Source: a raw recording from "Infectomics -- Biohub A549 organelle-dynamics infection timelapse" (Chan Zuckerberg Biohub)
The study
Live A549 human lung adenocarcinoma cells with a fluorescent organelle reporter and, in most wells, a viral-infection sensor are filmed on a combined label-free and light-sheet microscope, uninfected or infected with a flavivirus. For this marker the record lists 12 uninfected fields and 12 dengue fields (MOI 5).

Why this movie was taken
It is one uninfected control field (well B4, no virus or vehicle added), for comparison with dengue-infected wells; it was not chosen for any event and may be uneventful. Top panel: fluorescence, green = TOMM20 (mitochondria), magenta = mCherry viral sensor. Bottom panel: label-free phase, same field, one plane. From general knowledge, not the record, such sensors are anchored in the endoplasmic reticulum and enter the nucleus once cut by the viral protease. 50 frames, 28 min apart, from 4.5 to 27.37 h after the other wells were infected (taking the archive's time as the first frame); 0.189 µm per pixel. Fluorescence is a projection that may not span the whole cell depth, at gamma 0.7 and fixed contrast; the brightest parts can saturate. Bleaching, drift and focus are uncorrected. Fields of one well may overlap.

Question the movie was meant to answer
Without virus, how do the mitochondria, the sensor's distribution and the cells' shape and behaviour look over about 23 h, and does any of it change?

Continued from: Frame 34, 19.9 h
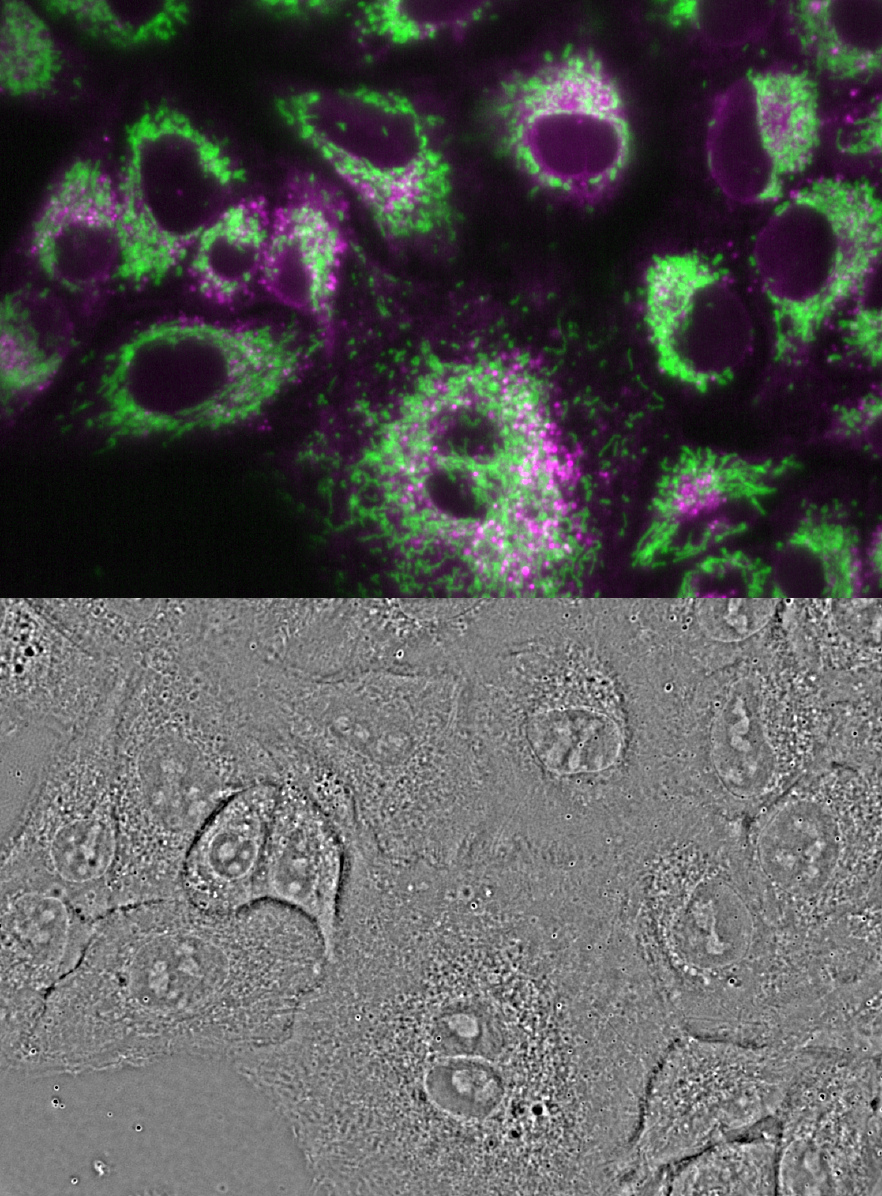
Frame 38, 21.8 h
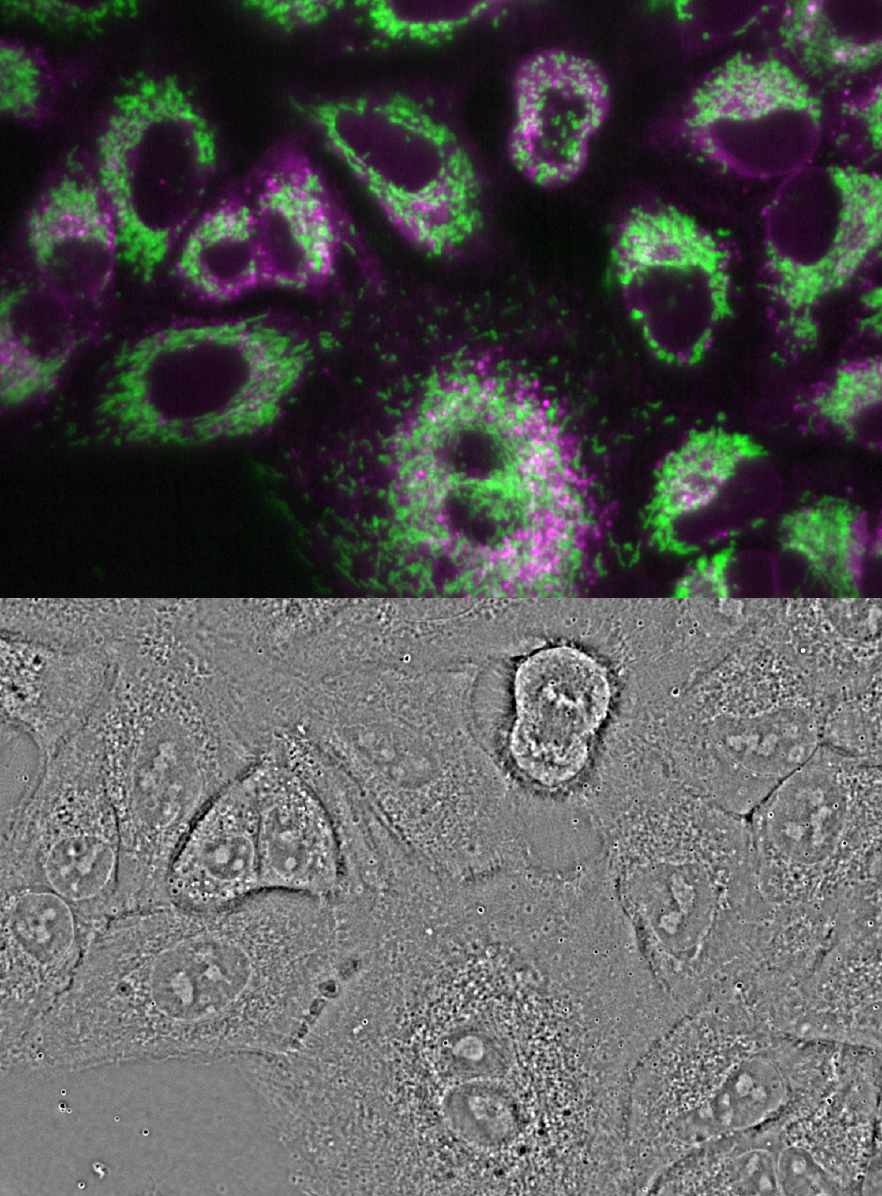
The cell above and to the right of the binucleate cell makes the seventh mitosis in this uninfected field. Its nucleus is intact at 20.8 h. By 21.3 h the nuclear outline is gone and sensor floods the centre, leaving a small dark patch, probably chromosomes. The cell has not yet rounded, so envelope breakdown can explain this without protease, and central mCherry can be mitotic. By 21.8 h it is a furrowed dumbbell held by retraction fibres, with short mitochondria and puncta around a dark core.

The sixth pair's upper daughter re-forms its nucleus and gathers its mitochondria away from its sister, repeating the second pair's pattern. The cell that wedged between the second pair swings its mitochondria from beside to above its nucleus, so caps reorient in cells that have not recently divided. In the upper-right cell, a daughter of the first division, nucleus and nucleoli make roughly a quarter turn together with the mitochondria, suggesting rotation of the whole assembly.

The fourth pair remains compact, straight-bordered and steep-edged. The binucleate cell is largely unchanged.

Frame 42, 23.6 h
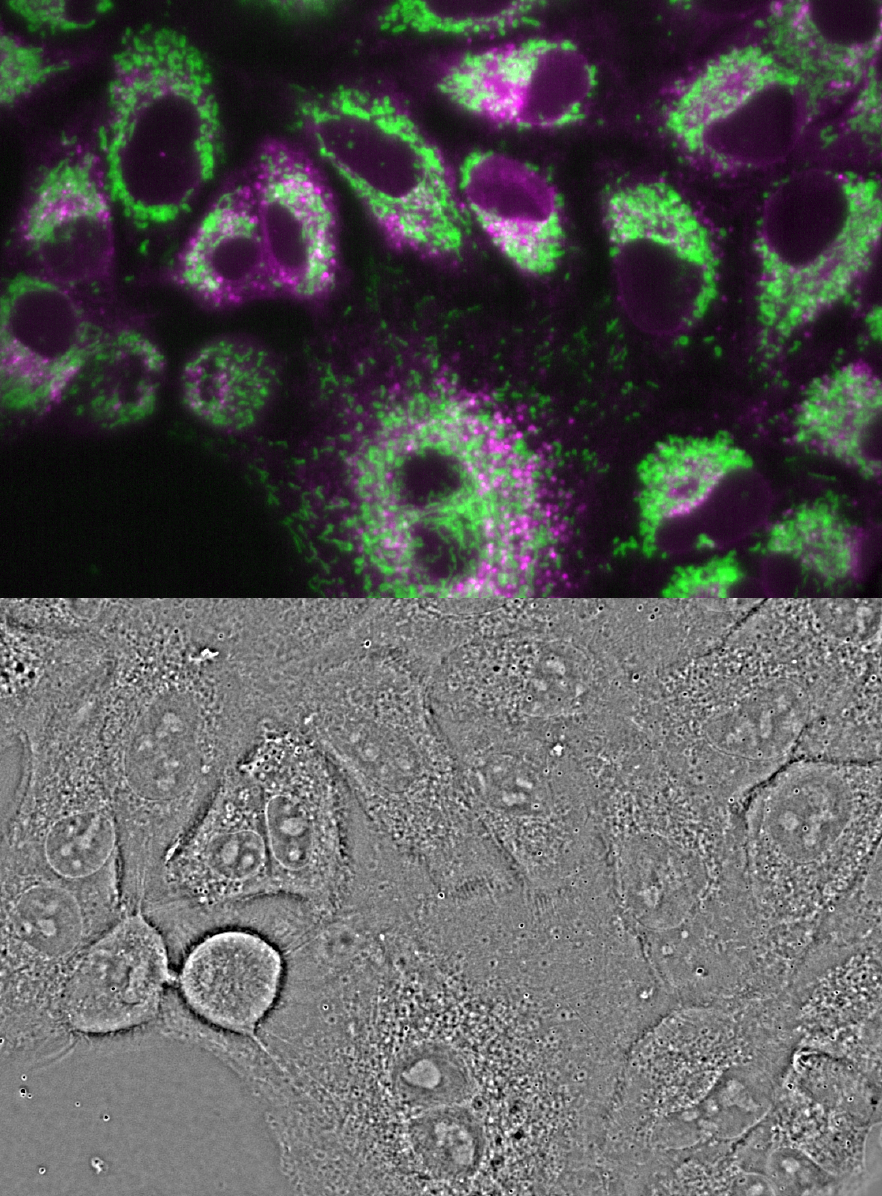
The seventh division finishes quickly, leaving two flat daughters with re-formed nuclei by 22.2 h and a bright remnant between them, probably the midbody. Each first gathers its mitochondria away from its sister, as the second pair and the sixth pair's upper daughter did. The upper daughter's mitochondria then swing to the left of its nucleus by 23.2 h, so this division-set polarity can be lost within about an hour.

Sensor haze fills both daughters' nuclei once they re-form, and it is not clearly new: its level by 23.6 h is close to that of their mother's nucleus before mitosis, roughly twice that of the binucleate cell's nuclei. With no virus present, this could be free mCherry fragments or overlying ER carried through the lineage. A control cell can therefore look partly "positive".

An eighth mitosis begins in the large cell below the fourth pair. It is flat at 22.7 h, contracted with its nuclear outline lost at 23.2 h, and two bodies joined by a narrow bridge at 23.6 h. The left body is already flatter; the right remains a ball with scattered mitochondria. Another rounded cell, cut off by the upper border at 22.7 h, may also be in mitosis.

The binucleate cell's nuclei drift about 9 µm, partly toward this neighbour and partly toward the lower edge, and still exclude sensor.

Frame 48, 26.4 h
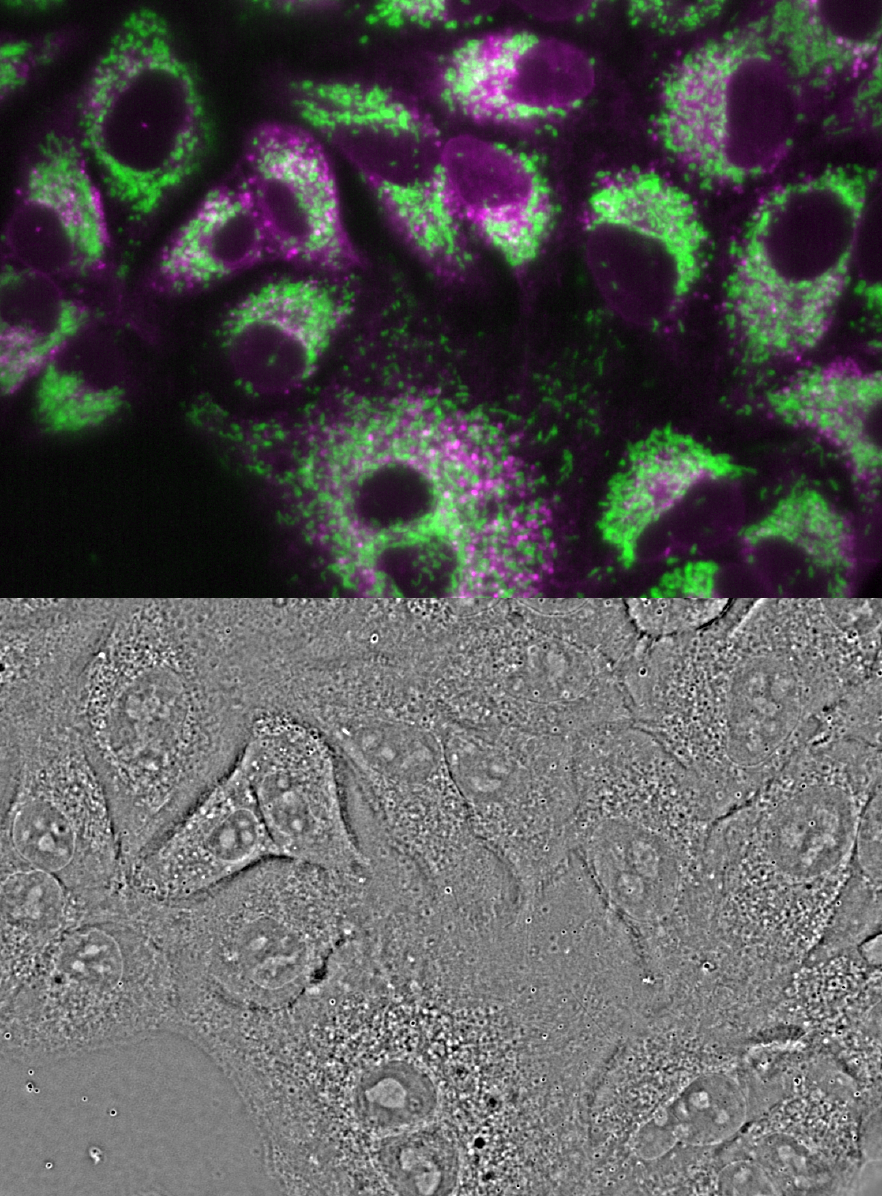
The eighth division ends with two flat daughters. The right one goes from a ball at 23.6 h to a spread cell with a nucleus by 24.1 h. A refractile remnant between the sisters, probably the midbody, is last clear around 25.0 h, but it does not time abscission, since in other cells such remnants persist after the bridge is cut (PMC7994562). Meanwhile the scattered mitochondria gather into one-sided caps by about 25.5 h, above and right of the right nucleus and below the left one, so their polarity is not a strict mirror image. They spread far faster than the still steep-edged fourth pair, perhaps because they have more room, though the eighth mother was also flatter than the fourth pair's.

The seventh pair's nuclei keep their sensor haze over four hours after division, so it is not a brief mitotic leftover. The lower daughter, where it is now somewhat stronger than at division, presses against its left neighbour and trails a sensor-containing tail, probably adhesive. That neighbour's mitochondrial ring splits into clusters at two ends of its nucleus, perhaps because contact squeezes its flanks.

The binucleate cell's mitochondria clear from over its upper nucleus by 25.5 h, leaving sensor exclusion unmistakable there. At the upper border, cut-off rounded cells at 24.6 and 26.4 h are probably further mitoses.

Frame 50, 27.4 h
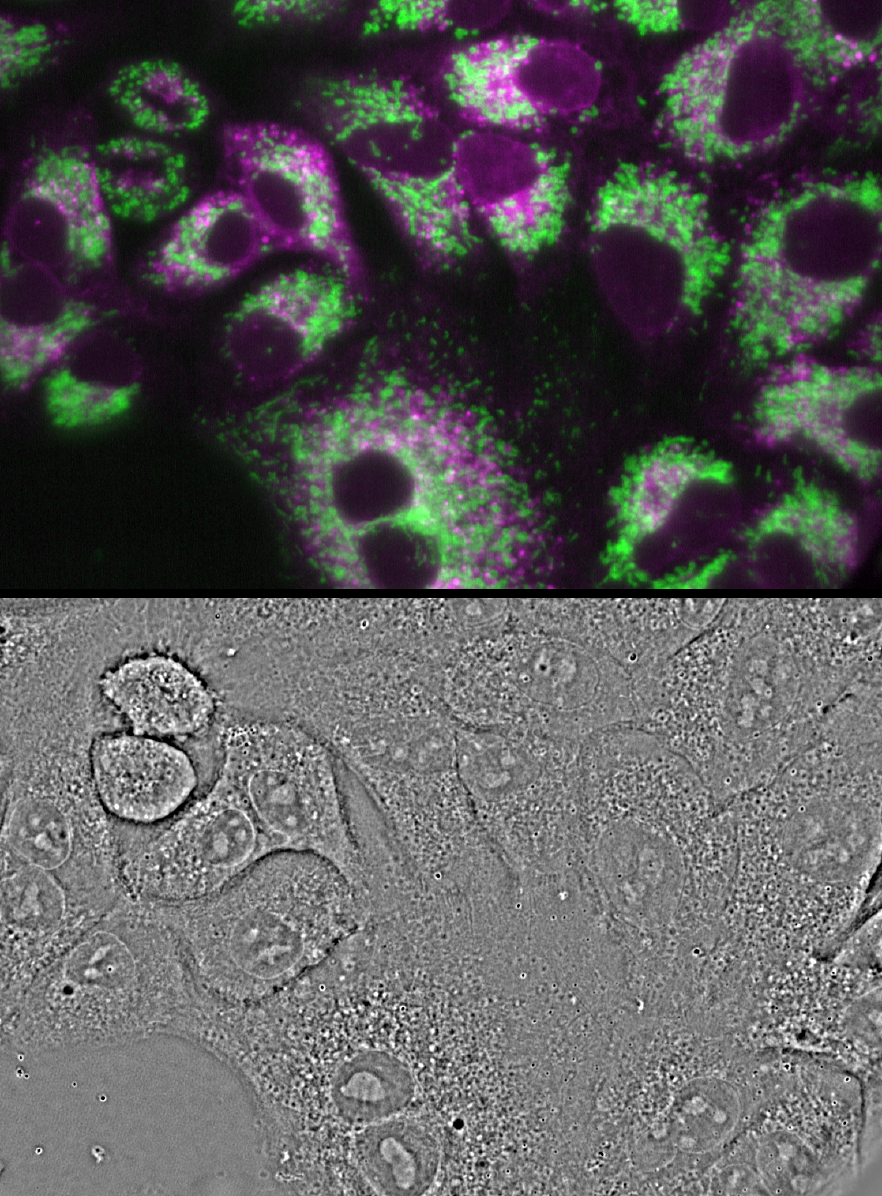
A ninth uninfected cell, above and to the left of the fourth pair, divides as the movie ends. It is flat with an intact nucleus at 26.4 h; by 26.9 h its margin has drawn in, its nuclear outline is gone and short mitochondria and sensor occupy the former nuclear area. By 27.4 h it is two rounded, steep-edged bodies. Mitochondria ring each one, and the dark bar in the lower body is probably its chromosomes.

As it rounds up, the fourth pair broadens toward it and its edges look less steep. That fits release from crowding, though focus has shifted and the pair's mother was steep-edged too.

The binucleate cell's mitochondria also appear to clear from over its lower nucleus, which is near the field border, so both nuclei now largely exclude sensor. It never divided in 23 h, but its nuclear pair has travelled about 35 µm toward the lower edge. Its brightest sensor puncta are dimmer than at the start, which turnover, bleaching or softer focus could explain.

The seventh pair's nuclear haze persists. Without virus, the main changes are repeated, transient mitotic reorganisation, cell movement and shifting mitochondrial polarity, while nuclear sensor varies between cells.

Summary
These uninfected A549 cells form a proliferating epithelial sheet in which mitosis repeatedly dismantles and rebuilds cell shape, nuclear envelope and mitochondrial arrangement. Nine cells divide within view, finishing at about 6.8, 8.2–8.7, 9.2–10.1, 11.5, 15.2, 19.9, 22.2 and 24 h, with the ninth separating at 27.4 h; rounded cells cut off by the upper border at 22.7, 24.6 and 26.4 h are probably more. Each rounds up, loses its nuclear outline and scatters short mitochondria, which both daughters inherit; in other cells, Drp1-driven fission does this. Nuclei usually re-form within an hour, and mitochondria often gather on the side away from the sister, probably around centrosome-anchored microtubules. One-sidedness can last over 11 h with a change of direction (second pair's upper daughter), or swing within about an hour (seventh pair).

Between divisions, cells move into vacated space, and one wedges between the second pair's sisters by about 11 h. The large binucleate cell advances a lamella by 6.8 h, closes the gap above it by about 12 h, carries its nuclei about 35 µm toward the lower edge and never divides. Its mitochondria spread more evenly around nuclei that largely exclude sensor. Most sensor stays cytoplasmic, partly in puncta.

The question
Without virus, the cells remain adherent, keep dividing and show no obvious widespread rounding or death. Interphase mitochondria form perinuclear caps, rings and peripheral threads (4.5, 10.1, 16.6 h); fragmentation is clear and transient in mitosis (21.8, 27.4 h). Shorter-looking mitochondria late in the binucleate cell could reflect softer focus.

The sensor remains mainly cytoplasmic, but some nuclei carry haze, including the seventh pair's from 22.2 to 27.4 h, and envelope breakdown mixes sensor into the centre. This haze is weak: about 0.14–0.2 of the display range after undoing gamma, against roughly 0.7 to saturation in many nuclei of a dengue field from 15.7 h on. It is probably not TOMM20 bleed-through or autofluorescence, because a control field without sensor is almost dark in the mCherry channel. In a comparable published ER-anchored reporter, mock-infected cells likewise gained no nuclear signal (PMC9640912). The binucleate cell's brightest puncta dim late, which turnover, bleaching or focus could explain.

The movie answers the descriptive question clearly for shape and division, but only partly for sensor location and slow mitochondrial change, because projection, focus and bleaching confound them. One control field cannot by itself show what dengue changes.

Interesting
1. Nuclear haze without virus may be a lineage property. The seventh pair's mother carried it at 7.8, 10.1 and 16.6 h at nearly the level its daughters show, two to four times that of several neighbouring nuclei, so mitosis does not create it. High expression, free mCherry fragments or overlying ER could explain it. The haze is clear, its source uncertain. Test with confocal sections, an ER marker and blots for cleaved sensor.

2. Slow post-mitotic spreading may be inherited rather than imposed. The fourth pair stays steep-edged for about 16 h, while the fifth and eighth pairs flatten within about an hour. Crowding could restrain it, but its mother was steep-edged from 4.5 h, so weak adhesion or high contractility in that lineage is equally possible. Confidence is moderate for the pattern and low for the cause, with so few pairs. Test by tracking many mothers and daughters on micropatterns, or by removing neighbours with a laser.

3. Mitochondrial caps may rotate with the nucleus. Around 18.5–19.0 h, the seventh pair's mother shifted its cap as its nucleoli tilted, and the cap briefly indented the nucleus, about two hours before mitosis; a first-division daughter made a similar quarter turn by 21.8 h. In other cells, dynein recruited to nuclear pores in G2 tethers centrosomes to the nucleus (PMC2850381), so coupling through centrosome, microtubules and dynein is plausible; confidence is moderate. Test by labelling centrosomes and chromatin, then disrupting LINC complexes or dynein.

